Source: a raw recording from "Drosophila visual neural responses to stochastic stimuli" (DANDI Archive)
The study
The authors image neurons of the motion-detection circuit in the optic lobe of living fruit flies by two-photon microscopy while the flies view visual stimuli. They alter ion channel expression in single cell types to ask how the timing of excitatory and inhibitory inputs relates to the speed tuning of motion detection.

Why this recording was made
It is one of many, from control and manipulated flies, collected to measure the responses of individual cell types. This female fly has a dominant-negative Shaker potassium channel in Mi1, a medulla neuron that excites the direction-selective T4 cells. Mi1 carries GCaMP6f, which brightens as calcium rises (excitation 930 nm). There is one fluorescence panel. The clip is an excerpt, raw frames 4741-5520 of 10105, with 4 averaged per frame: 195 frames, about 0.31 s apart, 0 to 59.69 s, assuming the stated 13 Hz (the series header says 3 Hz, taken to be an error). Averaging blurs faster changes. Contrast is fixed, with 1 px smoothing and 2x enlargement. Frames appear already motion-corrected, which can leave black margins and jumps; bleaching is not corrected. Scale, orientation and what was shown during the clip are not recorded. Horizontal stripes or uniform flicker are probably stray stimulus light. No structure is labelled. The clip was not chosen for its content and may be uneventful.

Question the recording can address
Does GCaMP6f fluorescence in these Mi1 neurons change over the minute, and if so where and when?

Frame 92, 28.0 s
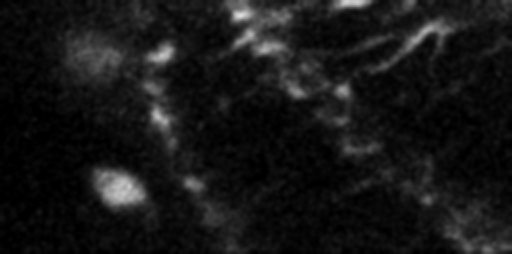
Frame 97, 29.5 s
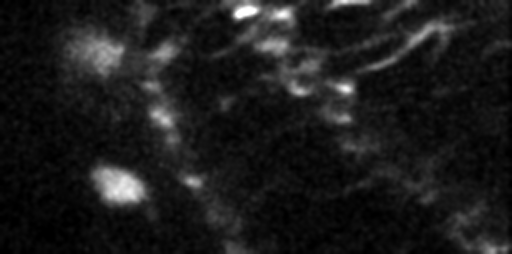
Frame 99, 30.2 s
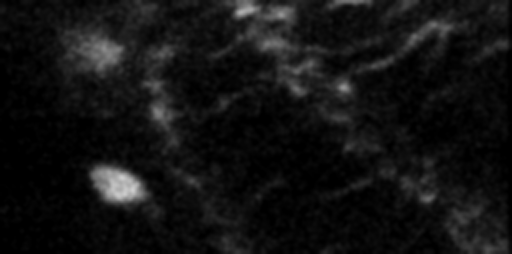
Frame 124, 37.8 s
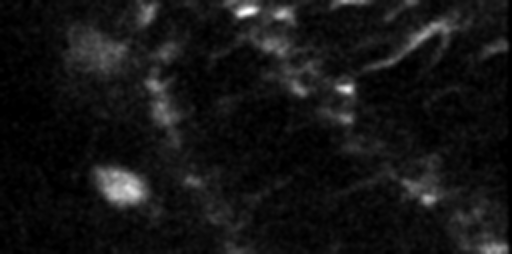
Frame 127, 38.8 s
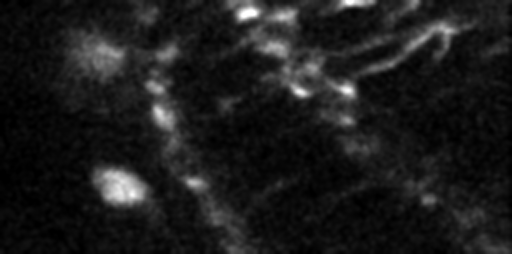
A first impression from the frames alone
A local column group flares just before the shared rise, then fades as the others climb. Seen: this group is bright at 27.1, 37.2 and 57.8 s, each time while the rest of the arbors are still low or just starting to rise. It then fades as the distal row and upper second row brighten (28.0, 38.8, 58.8 s). The order repeats in three of the six rises. A flare at 50.5-51.1 s, while the main arbors were declining, fits the same opposition. Known: columnar medulla neurons in this pathway can have antagonistic surrounds. Inference: wide-field excitation may suppress this column, or a stimulus edge may reach it first. An onset seen only by some columns would also do. The group is silent before the 47.7 s rise, so the order is not obligatory.

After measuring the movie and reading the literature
One Mi1 cluster flares out of step
In one minute from one fly, a small cluster of Mi1 nerve endings lit up in five short episodes that did not reliably follow its neighbours' ten-second rhythm, and nothing measured shows that the neighbours switched it off.

The tests that would settle the cause cannot be run: there is no stimulus log, receptive-field map or full recording. The tests that could be run for a fixed order or suppression do not support either convincingly.

Mi1 cells each serve one visual column, so columns viewing the same stimulus should brighten together. Most of this field does, rising about every 10 s (8.0, 17.85, 27.7, 37.85, 47.7, 58.15 s). An alternating stimulus and rest is inferred.

The cluster near the end of the slanting neurite is out of step. It shows five episodes, starting at 0.3, 26.2, 36.9, 50.5 and 57.8 s, each about threefold. They keep the cluster's shape and do not track movement or background. The reader's flares at 27.1, 37.2 and 57.8 s are therefore real.

The order is weak. Three of six shared onsets have a flare just before (p=0.10). A lower threshold gives five of six (p=0.031) and another gives four of six (p=0.27), uncorrected for five thresholds; lead correlation has p=0.057. A weak lead is possible. Flares also fall within shared activity at 0.3-0.6 and 50.5-51.1 s.

Suppression predicts a negative relation and a dip. Correlation is +0.03. The level after onset is lower than mid-gap at two of six onsets, with mean change near zero and an interval of about -6% to +6%. The seven main peaks halve in 0.3-0.9 s whatever the neighbours do. The fading is adequately explained as the end of a short transient. A dip hidden by low resting calcium is not excluded.

One measurement goes against a fully private column: the cluster covaries with the region to its lower right (r=0.365, surviving removal of background and shared signal) and weakly with the corner varicosity (0.19). Boxes on other sides give 0.19-0.27, so light spill contributes but may not explain all. A regional visual drive is thus the main rival.

In five other movies, 1 of 208 regions showed the order at p<0.05; local out-of-phase events appear in four but with weak phase fits, and a stricter screen found none.

Processing: averaging four frames blurs events under 0.3 s and limits decay and lead timing but would not create a threefold local rise. Fixed contrast clips one peak. Motion correction is not a likely source. Excerpting 60 s of about 777 s, and choosing the cluster after viewing, can easily make three of six look like a rule.

Nearest opened paper: PMC13211874. What remains is one example of a column out of step, cause untested. The source paper could not be opened.

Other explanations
1. A stimulus element or regional drive reaches this part of the field early. For: co-activity with the lower-right region and corner; corner rises before 4 of 6 onsets, and thick neurite and x345 column drift up before some; the threshold and lead hints. Against: no suprathreshold flare before 8, 17.85 or 47.7 s; equal flares at 0.3-0.6 and 50.5-51.1 s. Needs the stimulus log, which is not available. About 20%.
2. Wide-field excitation suppresses this column. For: Mi1 receives C2 feedback suppression (PMC13211874). Against: no dip (95% interval about -6% to +6%), zero correlation, flares during shared activity, half-decay at 26.2 and 27.1 s before the shared signal exceeds 0.14. About 5%; a low-calcium floor could still hide a dip.
3. Retinal saccades moving a local field over a contrast (PMC10103069). No eye data; a possible cause under the best explanation, not separately scored.
4. Motion, focus or stray light. Against: preserved shape, no shift correlation, steady background, spatial confinement. About 3%.
5. Raised excitability from dominant-negative Shaker. Untestable: one control movie, different region and brightness, 0 of 50 such ROIs. About 5%.

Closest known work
Nearest opened: PMC13211874, GCaMP6f imaging of Mi1; full-field light gives transient then plateau responses, and C2 feedback lowers Mi1 gain. Same cell and indicator; in the passages read, no out-of-step single-cluster flares. What is left as new is only this one uncontrolled example; independent responses of columns with different receptive fields are expected.
PMC8891015 (opened): Mi1 white-noise receptive fields by patch clamp; cells near the screen edge excluded to guarantee surround coverage. Different method; no flares in the passages read.
PMC10103069 (opened): spontaneous retinal saccades activate lobula plate neurons; not Mi1 calcium.
PMC7485980 (opened): L2 and serotonin; not close.
PMC6079023 (not opened; abstract): Mi1 calcium falls when L1 is stimulated.

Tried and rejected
Soma and whole-frame registration, unregistered and background checks, circular-shift nulls, five thresholds, Rayleigh test, decay by shared state, dip test with interval, correlation maps, spill-control boxes around the cluster, screens in five other movies. The screen recovers the visible flares in the main movie (24.6, 26.2, 37.2 s), so it can detect such a case. Two script errors were rerun. Not possible here: alignment to the stimulus log, receptive-field mapping, the full 10,105 raw frames, eye tracking, matched controls.

